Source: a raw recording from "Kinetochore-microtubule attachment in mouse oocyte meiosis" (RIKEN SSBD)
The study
The authors ask how the stability of kinetochore-microtubule attachments is regulated in space and time during meiosis I in mouse oocytes, looking at Aurora B/C kinases, Cdk1, BubR1 and the phosphatase PP2A.

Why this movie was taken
It is one of several recordings of oocytes expressing different PP2A regulatory subunits (B56, B55 or PR72) tagged in the same way, apparently so that their localisation can be compared. Nobody chose it for what it shows, and it may be uneventful. This oocyte expresses B56 (isoform not stated) fused to three mEGFPs. No drug or other treatment is stated. Left panel: fluorescence, green the B56 fusion, magenta H2B-mCherry (chromosomes), a maximum projection of 17 confocal planes 1.5 µm apart, so depth is lost. Right panel: transmitted light, middle plane only. Field 30 µm, so only part of the cell is seen. 66 frames about 15 min apart, 0 to 976 min; the stage at time 0 is not recorded. Two frames are missing and black. Whole-field jumps are probably microscope re-centring. Contrast is fixed per channel for this movie alone, so a weak channel can show mostly background; bleaching is uncorrected.

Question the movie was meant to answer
Where is the B56 fusion relative to the chromosomes, and does its distribution or intensity change over time?

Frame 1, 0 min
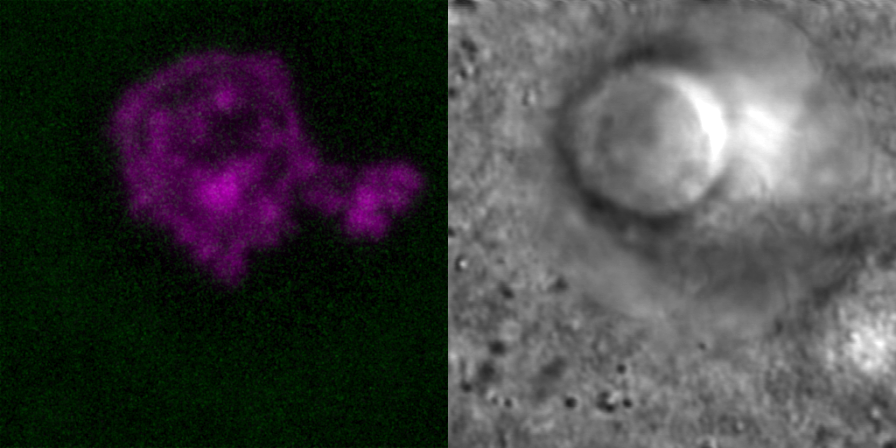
This mouse oocyte appears to be at, or very close to, the germinal-vesicle stage, in meiotic prophase arrest with Cdk1 still restrained or only just rising. In transmitted light, a large round nucleolus, about 10 µm across, sits in a smooth nuclear area surrounded by granular cytoplasm. H2B-mCherry shows chromatin wrapped around that nucleolus and extending into the nucleoplasm, with a few brighter clumps, probably pericentromeric heterochromatin. No individual bivalents are resolved, though the ragged outline could mean condensation is beginning. I cannot tell whether the nuclear envelope is fully intact.

When Cdk1 activates, such oocytes normally break down the envelope, condense their 20 bivalents and build a spindle without centrosomes. Kinetochores then attach over several hours before anaphase I and polar body extrusion. Aurora B/C phosphorylation destabilises attachments; PP2A opposes it, and in other work B56 subunits bring PP2A to kinetochores by binding BubR1. The movie asks where and when B56 gathers relative to chromosomes.

For now, B56-3mEGFP is faint and diffuse in the cytoplasm, seemingly weaker in the nuclear area, with no convincing chromosomal foci. That fits a mainly cytoplasmic pool before kinetochores assemble their outer layers, but the signal is near noise, so a small nuclear pool cannot be excluded.

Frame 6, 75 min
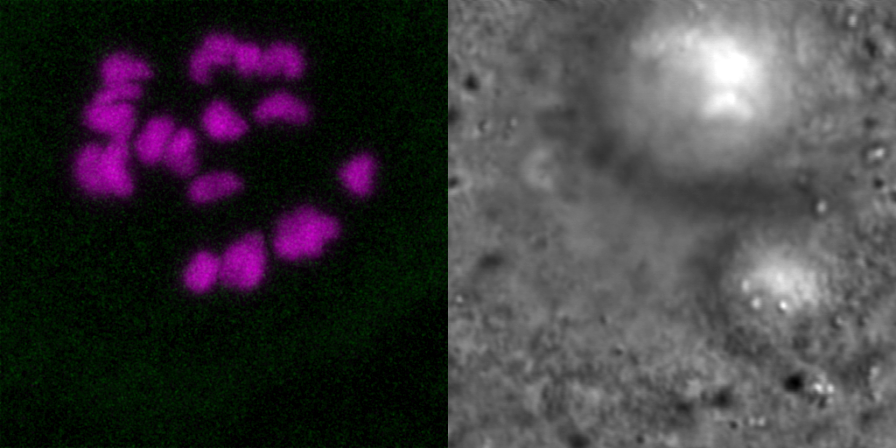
The oocyte has now entered meiosis I, which places the first frame just before nuclear envelope breakdown. By 15 min the nucleolus had gone and the chromatin had drawn into one compact mass plus a smaller cluster a few micrometres away, as expected when rising Cdk1 activity drives nucleolar disassembly and condensin-dependent compaction. From 30 min both resolved into separate bodies, including a ring-shaped one that is probably a bivalent held by two crossovers.

Between 45 and 75 min these bivalents moved apart and the small cluster joined the rest. They now lie scattered, many around a largely chromosome-free centre. In other mouse oocyte work, microtubules gather into a ball and carry bivalents outward over its surface before the spindle becomes bipolar. That probably explains the spreading here, but microtubules are unlabelled.

B56-3mEGFP still shows no paired foci on the bivalents, only a near-noise cytoplasmic haze. Kinetochores may not yet have recruited enough B56 to detect, though faint foci could be missed.

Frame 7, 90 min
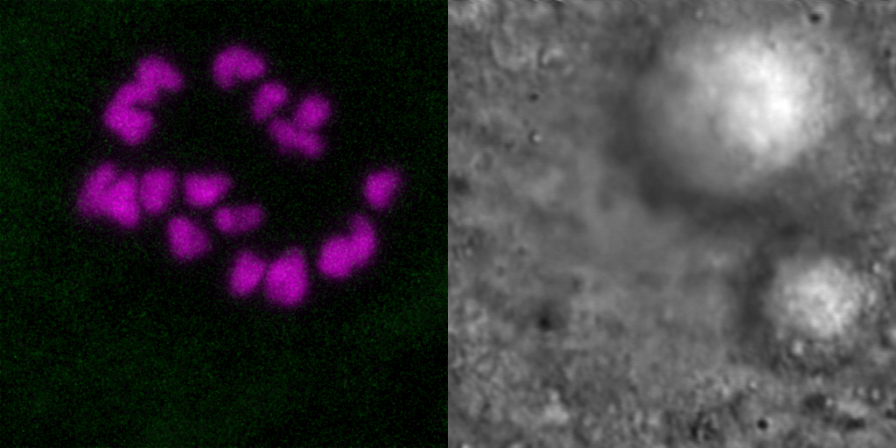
The bivalents keep spreading and sorting around the empty centre rather than aligning. At 75 min, two bivalents lay in the upper middle of the group. That region is now clear, and most chromosomes trace an irregular loop, with a few still inside. Clusters have loosened, so more bivalents stand alone with visible bends or two-lobed outlines. In other mouse oocyte work, bivalents form a belt around the young spindle during prometaphase, so this could be an early belt or a microtubule ball seen in projection. The lost depth leaves both possible, and 15 min is too long to follow each bivalent.

Such rearrangement fits weak, lateral microtubule contacts better than stable end-on attachment, but attachments are not visible. B56-3mEGFP still forms no clear foci on the bivalents; its near-noise haze looks slightly stronger in the surrounding cytoplasm than among the chromosomes. Any kinetochore pool of the fusion is therefore below detection during this early reshuffling.

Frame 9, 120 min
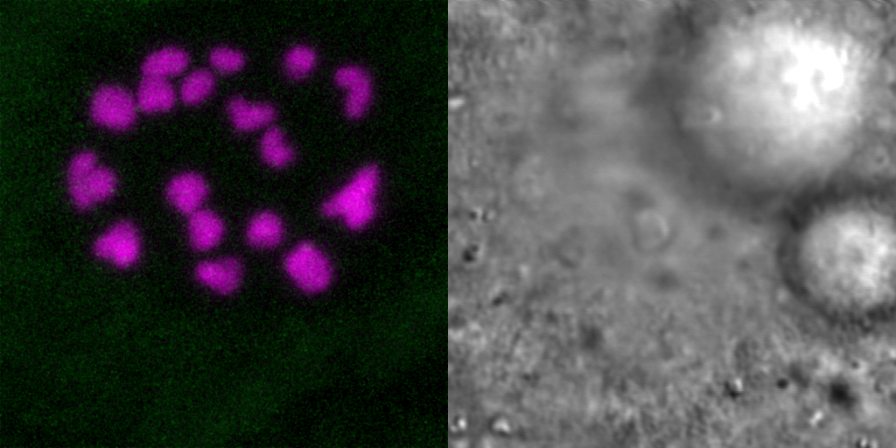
The bivalents are still in early prometaphase, but they are now redistributing rather than spreading further. The group keeps about the same extent, roughly 21 by 17 µm. Within it, crowded clusters have broken up by 105 min, and by 120 min two bivalents again lie in the upper interior. The clearing I noted there at 90 min was therefore temporary, not a step towards a lasting belt. Bivalents scattered both at the rim and across the interior fit a projected shell around a microtubule ball somewhat better than an open belt seen face-on, although a broad or tilted belt remains possible.

Many bivalents look rounder, which could mean further compaction or simply rotation towards the viewer. Probably motors and dynamic microtubules push them about while few attachments hold firmly; no metaphase plate has formed.

B56-3mEGFP still shows no foci on the bivalents, and its weak cytoplasmic haze has not clearly changed. Detectable B56 enrichment therefore does not accompany this reshuffling.

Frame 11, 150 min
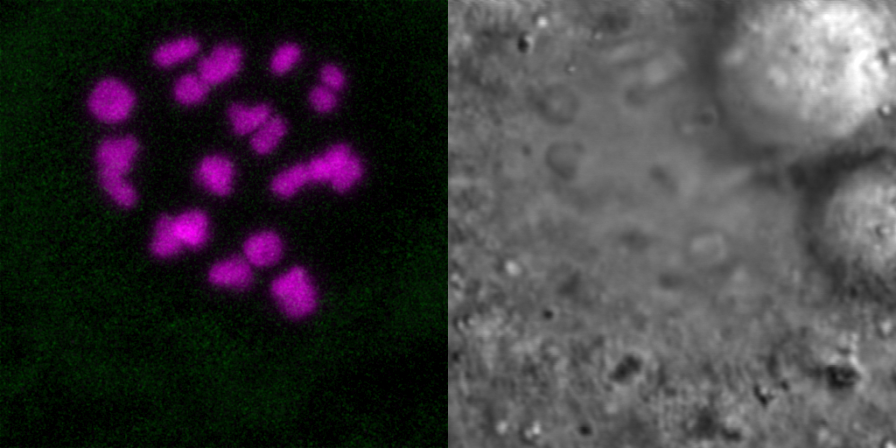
The bivalents are still in prometaphase, and their shared space is changing shape without forming a plate. The group, about 21 by 17 µm at 120 min, is now roughly 19 by 19 µm: bivalents on one flank moved inward while those at the lower edge moved outward. Many keep the same neighbours over 30 min and shift only 1–3 µm, so movement is slower than in the earlier spreading. One hook-shaped bivalent now appears as two linked lobes, either by rotating or because opposing pulls are beginning to stretch its homologues; projection cannot separate these.

In transmitted light, the bivalents lie in a granule-poor zone, probably where microtubules exclude organelles. Outlines matching both rim and interior bivalents appear in this single plane, which slightly weakens my shell interpretation, although transmitted light also picks up out-of-focus objects.

B56-3mEGFP still forms no paired foci, and its haze remains slightly stronger outside this zone. Any kinetochore pool stays below detection.

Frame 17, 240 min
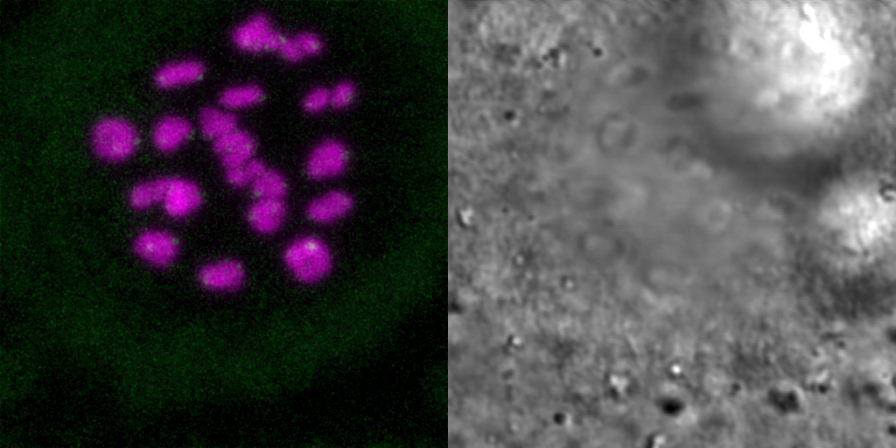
B56-3mEGFP is now gathering at small sites on the bivalents, so my earlier "no foci" reading no longer holds. A few faint spots appear at 165 min, clearest on the large bivalent at the lower edge; about ten are discernible by 180–210 min, and at 240 min around 30 mark bivalent ends or margins. These are probably kinetochores, though no kinetochore marker confirms it. The cytoplasmic haze stays level over these 90 min while the chromosome region remains darker, so rising expression does not readily explain the foci; local binding does. In other mouse oocyte work, rising Cdk1 and Plk1 activity and BubR1 phosphorylation bring PP2A-B56 to kinetochores [PMC7072534], where it would counter Aurora B/C and begin stabilising attachments.

The bivalents remain in prometaphase. Several have drawn into a short, slanted central row while others stay scattered around it, and several elongated outer bivalents share similar tilts. This may reflect an emerging spindle axis, but no complete plate has formed.

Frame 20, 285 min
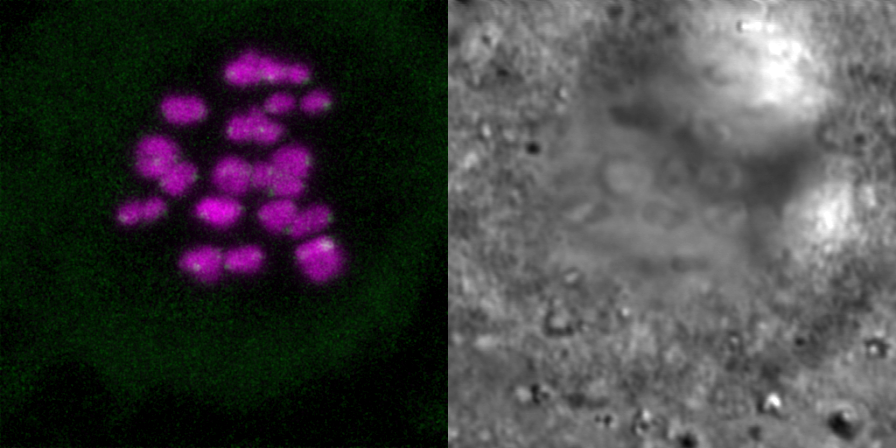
The bivalents are congressing without yet forming a plate. Their group contracts from about 18 by 19 µm to 15 by 16 µm as outer bivalents move inward. The slanted central row at 240 min was transient: it loosened by 255 min, and interior bivalents regrouped. More telling, most elongated bivalents now lie nearly parallel, so a common spindle axis is probably emerging, with opposing forces turning homologues toward opposite poles. Near the top right, one two-lobed bivalent looked compact at 255–270 min, but two lobes now lie about 2.5 µm apart with a clear gap. Pulling across its chiasma would explain this; rotation, or two different bivalents lying side by side, could too.

B56-3mEGFP keeps accumulating: its chromosomal excess over the surroundings roughly doubles from 240 to 285 min, and spots increase from about 29 to 35, while the cytoplasmic haze and H2B signal stay level. Several spots sit at the ends of these aligned bivalents, where kinetochores would face the poles. This strengthens the kinetochore reading and would place increasing PP2A where it could help stabilise attachments, which are not visible.

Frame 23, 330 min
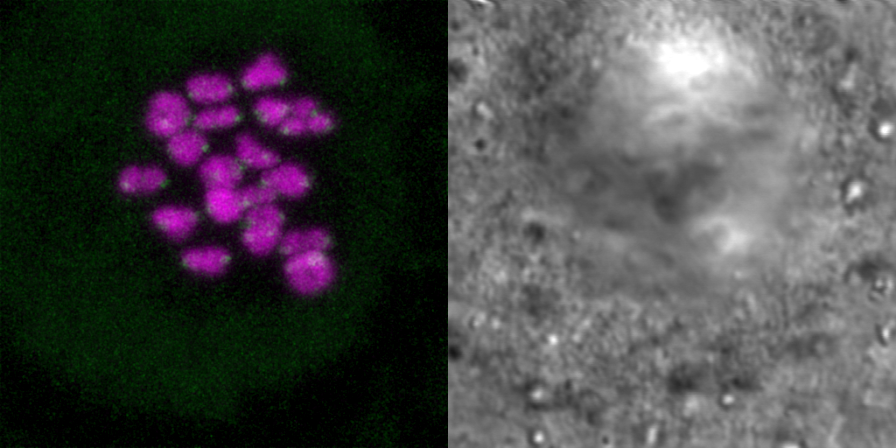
The bivalents are still in prometaphase, but many lie parallel with B56-3mEGFP at their ends, as expected if sister kinetochore pairs are turning toward opposite poles. By 330 min the fusion marks both ends of several, including the top bivalent, the slender one just below it and the lowest elongated one. This is the clearest support yet for the kinetochore reading. The pool is also still growing: spots rise from about 35 to 46 and the chromosomal excess by about half since 285 min, with haze and H2B steady. A gradual build-up of PP2A-B56 would steadily shift the balance against Aurora B/C.

No plate is visible yet: the group remains about 15 by 16 µm, and bivalents stay spread along their shared axis. Orientation is not locked either, as the brightest bivalent was elongated until 315 min, then became round, probably by tilting. The large lower bivalent also remains outside. Some attachments may therefore still be turning over despite kinetochore B56.

The separated lobes seen at 285 min have merged into a cluster, which makes stretching of a single bivalent less likely.

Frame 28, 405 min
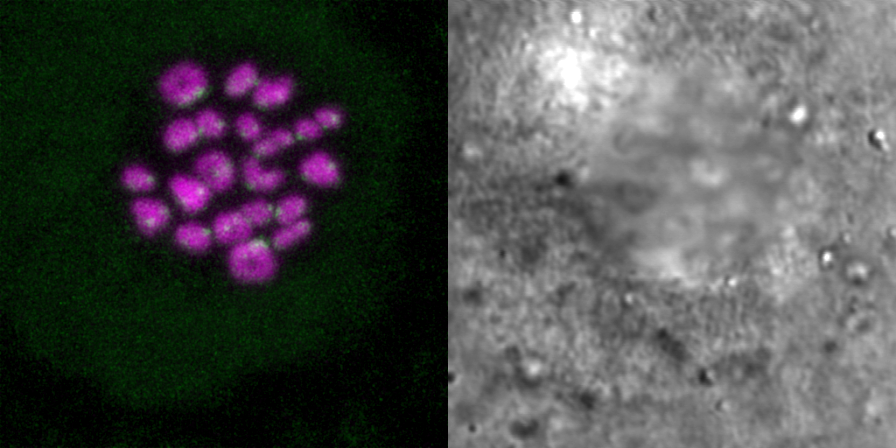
The chromosome group is probably turning so that its spindle axis tips toward the viewer. At 345–375 min most elongated bivalents still share one direction; by 390 min this agreement weakens, and at 405 min they look rounder and better separated within a compact disc about 15 µm across. A forming plate seen nearly end-on would look like this. Bivalents still failing to align would also look spread, and lost depth keeps both possible, so neither congression nor its failure can be read from this view.

B56-3mEGFP continues to accumulate on the bivalents, its chromosomal excess nearly doubling since 330 min while the cytoplasmic haze and H2B change little. Besides spots at ends and margins, a weaker signal now extends over bivalent bodies. On the two large, ring-like bivalents at the rim, it concentrates on the side facing the group, most strongly on the lower one. Both kinetochore pairs may face inward there, or pairs facing opposite poles may superimpose in projection. In other mouse oocyte work, PP2A-B56 builds up on kinetochores toward metaphase I independently of tension and outbalances Aurora B/C [PMC7072534]. A continuing rise fits that timing, though activity is not measured.

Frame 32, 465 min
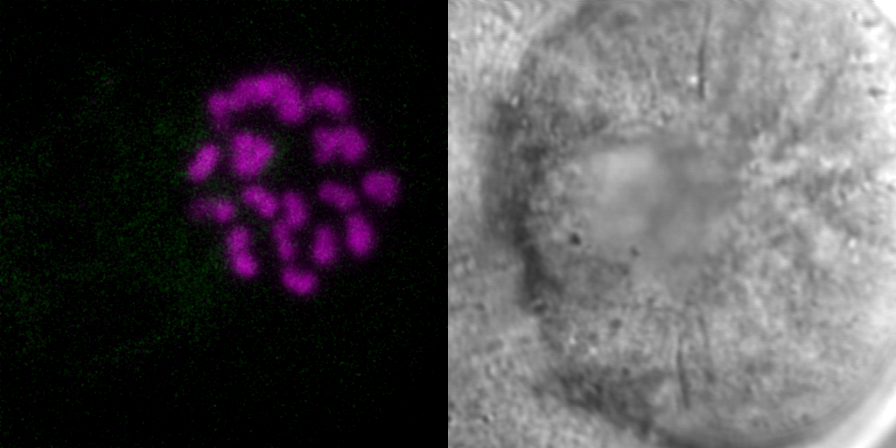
The oocyte has probably begun anaphase I after about 7.5 hours. Through 435 min roughly 20 rounded or ring-like bivalents form a disc about 14 by 15 µm whose long axes no longer agree, as in a metaphase plate seen nearly end-on. B56-3mEGFP stays on the group-facing sides of the two large rings.

By 450 min the rings are gone, the bodies are smaller, uniformly slender and slightly more numerous, and their total projected area falls by about a sixth. Cleavage of arm cohesin, letting homologues part along the viewing axis, would do this. The plate turning so that rings appear edge-on could mimic the shapes.

Turning alone does not explain B56-3mEGFP, however. Between 435 and 450 min its chromosomal excess halves and its spots drop from about 60 to 20, although the cytoplasmic haze does not fade and H2B falls only about 10%. B56 is therefore probably leaving the chromosomes, as expected when falling Cdk1 activity undoes the phosphorylation that recruits it. At 465 min spots are undetectable; by then the haze has also faded and a curved cell margin is in view, so a depth shift deepens this last drop.

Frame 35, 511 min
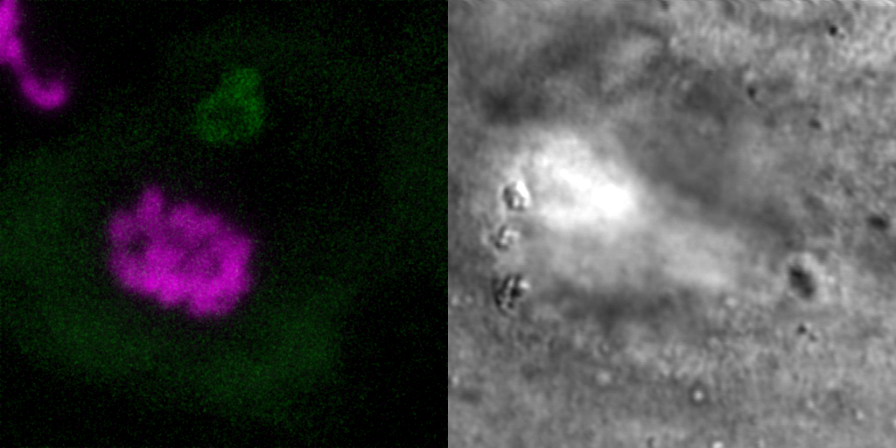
The oocyte is completing anaphase I, with its homologues divided into two sets. At 480 min one set spreads into a wide arc of slender bodies inside a rounded, granule-poor outline, probably the emerging polar body; a second is only a dim, out-of-focus disc about 10 µm across, so the sets first parted largely along the viewing axis. By 496 min this second set is sharp, a compact mass about 9 µm across, apart from the looser one. Both remain at 511 min. Re-centring and depth prevent measuring their movement.

B56-3mEGFP concentrates in a rounded body lying between the sets, about 6–7 µm wide at 480 min, brighter by 496 min and roughly 6 by 4 µm at 511 min. This is probably the spindle midzone narrowing into a midbody. In sister oocytes of the same dataset a similarly bright B56 body sits at the constriction between oocyte and polar body, which supports this. In other cells a KIF4A–PP2A-B56 complex regulates the anaphase central spindle [PMC7108865]. Although cytoplasmic haze is visible again, neither set shows foci. PP2A-B56 has therefore moved from chromosomes to the region between them.

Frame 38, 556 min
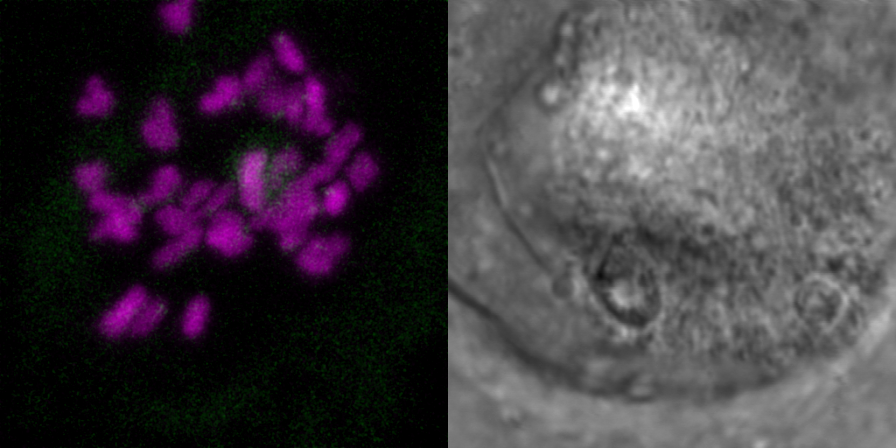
The chromosomes of this oocyte are loosening from their tight post-anaphase packing without forming a nucleus. The compact set opens by 526 min into a ring around a clearer centre, while the other remains a long arc. By 556 min many short, condensed bodies, probably dyads, are individually visible and the two sets can no longer be told apart. Mouse oocytes normally enter meiosis II directly as Cdk1 activity returns, so this could be early meiosis II, though turning of the cell or overlap in projection may contribute.

In transmitted light, a smooth compartment holding the arc-shaped set borders granular cytoplasm, with membrane-like lines between them at 541 min. That fits polar body formation, but one plane cannot prove closure.

The B56-3mEGFP body continues to tighten, becoming smallest and brightest at 541 min, about 3 µm across, as a midzone compacting into a midbody should. At 556 min it looks broader and dimmer, about 4 µm, projected among the chromosomes. It does not coincide with the membrane tip at 541 min, which leaves the midbody reading provisional. Meanwhile faint B56 foci reappear, a few on the arc at 541 min and many on scattered chromosomes at 556 min. They are weak, but suggest that B56 is beginning to reload.

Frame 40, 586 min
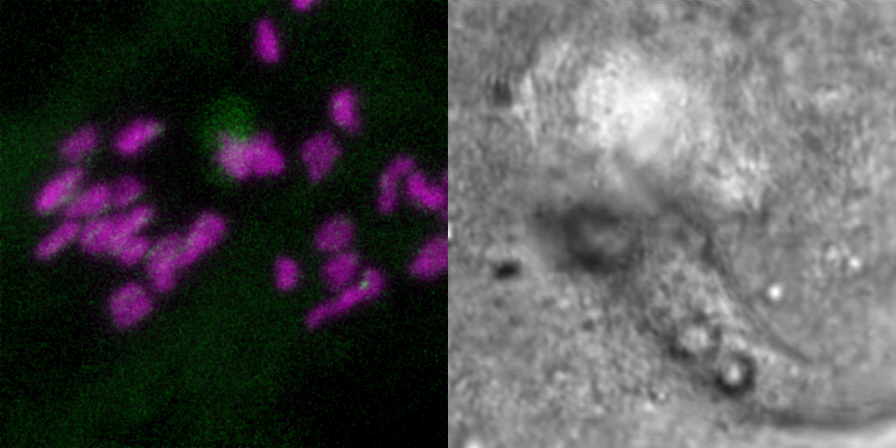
The oocyte's chromosomes are again in two groups, so their mixing at 556 min was probably overlap in projection as the cell turned. At 571 min they still form one continuous band. By 586 min one set is a cluster of slender, mostly parallel dyads about 12 µm across, while the other is more scattered and partly outside the field. Their parallel alignment would fit a meiosis II spindle beginning to organise, though microtubules are unlabelled. No chromosomes have decondensed.

In transmitted light, a membrane-like boundary sharpens between granular and smoother cytoplasm, and the two groups lie largely on opposite sides, which strengthens the polar body reading.

The B56-3mEGFP body persists through 571 min as a round patch about 4 µm wide, and at 586 min lies near the boundary's inner end, as a midzone or midbody remnant should. Two chromosomes lie beside it, possibly left behind or merely projected there. B56 is also reloading: foci and streaks, often at chromosome ends, are clear by 571 min, and by 586 min they mark much of the parallel cluster while the scattered set shows few. The haze recovers over the same interval, so better imaging depth contributes, but the difference between sets appears within one frame.

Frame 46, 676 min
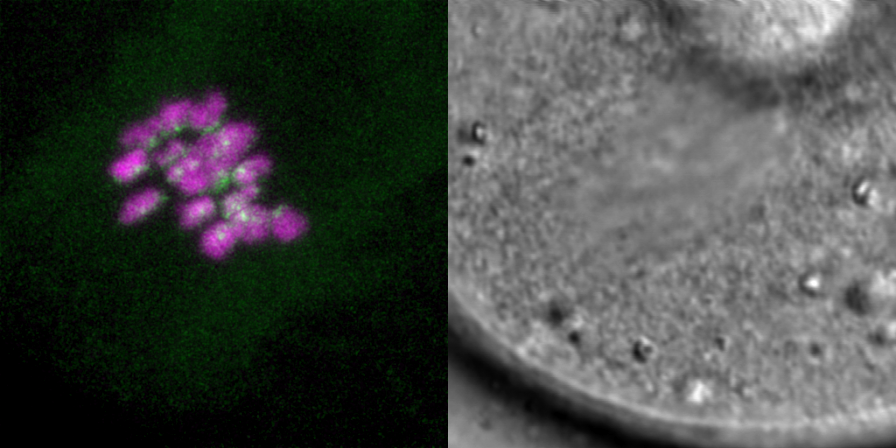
The retained chromosomes are building meiosis II in the oocyte while B56-3mEGFP accumulates on them. By 601 min one set lies outside a rounded, membrane-bounded compartment and the other largely within it, firmly supporting polar body formation and identifying the compact cluster as the oocyte's set. By 661–676 min its dyads occupy a smooth, streaked, granule-poor zone, probably the meiosis II spindle. Many dyads point along the streaks, but remain spread over roughly 13 by 11 µm, so this is probably prometaphase II rather than a tight plate.

B56-3mEGFP marks most of these dyads, first as faint spots and streaks, then as clearer foci by 646–661 min. Its chromosomal excess more than doubles from 601 to 676 min with little change in cytoplasmic haze. Several foci sit at one end, as expected for mouse telocentric centromeres. In other work, PP2A-B56 acts both at kinetochores and, through SGO2, on pericentromeric cohesin [PMC7072534]; these pools are not separable here. Polar body chromosomes carry only occasional weak foci while visible, although they soon leave the field and may lie at a different depth. The presumed midzone patch dims by 616 min and then leaves the field.

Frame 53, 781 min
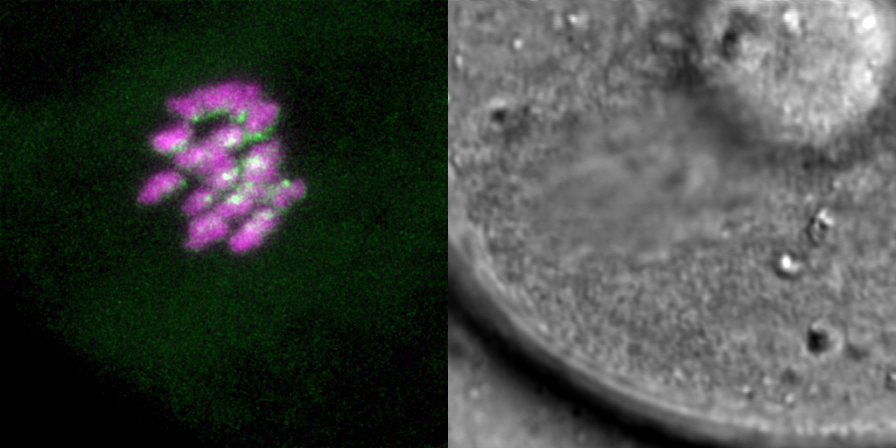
The oocyte's dyads are reshuffling within the meiosis II spindle and drawing together slowly, still without a tight plate. Dyads that stood apart at 691–706 min, above and to the right of the main cluster, are no longer isolated by 781 min. The group is now about 11 by 11 µm, and most separate dyads lie nearly parallel to the long axis of the granule-poor zone, presumably the spindle. This suits late prometaphase II, although a plate tilted toward the viewer would also look broad.

B56-3mEGFP remains on the dyads, and its foci stand out better from 751 min while the cytoplasmic haze does not rise. This suggests continued local accumulation, though overlap in projection contributes. Around the rim, foci mostly sit on the inward-facing ends, joining into an arc under the uppermost dyads. Centromeres are therefore probably held centrally with arms trailing outward, strengthening the telocentric-centromere reading. Kinetochore and pericentromeric pools remain inseparable, and no sister separation is visible.

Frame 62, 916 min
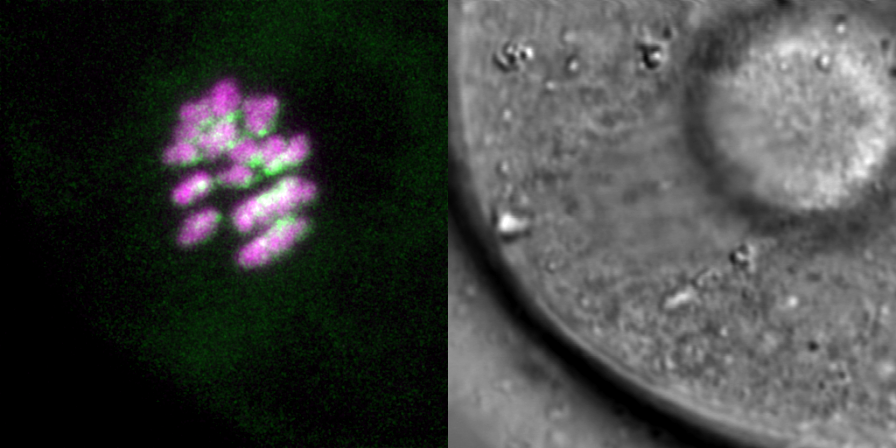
The oocyte is holding in meiosis II with its dyads still moving within the spindle, and sister chromatids do not separate. The dyads have not kept drawing together, as I suggested at 781 min: they spread to about 13 by 11 µm at 841 min and occupy about 10 by 13 µm at 916 min. They look rounder and better spaced at 901 min but elongated and parallel at 871 and 916 min, so the spindle is probably tilting, on top of real rearrangement. Unfinished alignment and a tilted metaphase II plate both remain possible. Unfertilised mouse eggs normally arrest at metaphase II, when Emi2 restrains APC/C.

B56-3mEGFP keeps accumulating on the dyads: its chromosomal excess grows by about 45% from 781 to 916 min, while H2B rises only about 10% and the cytoplasmic haze falls slightly. At 871–901 min its foci again lie on the inward ends of many rim dyads and at junctions between central ones, supporting central centromeres with outward arms. At 916 min it also looks more extended along two lower dyads, perhaps through overlap. A growing pool fits PP2A being recruited to stabilise attachments or protect cohesin, but neither function is measured.

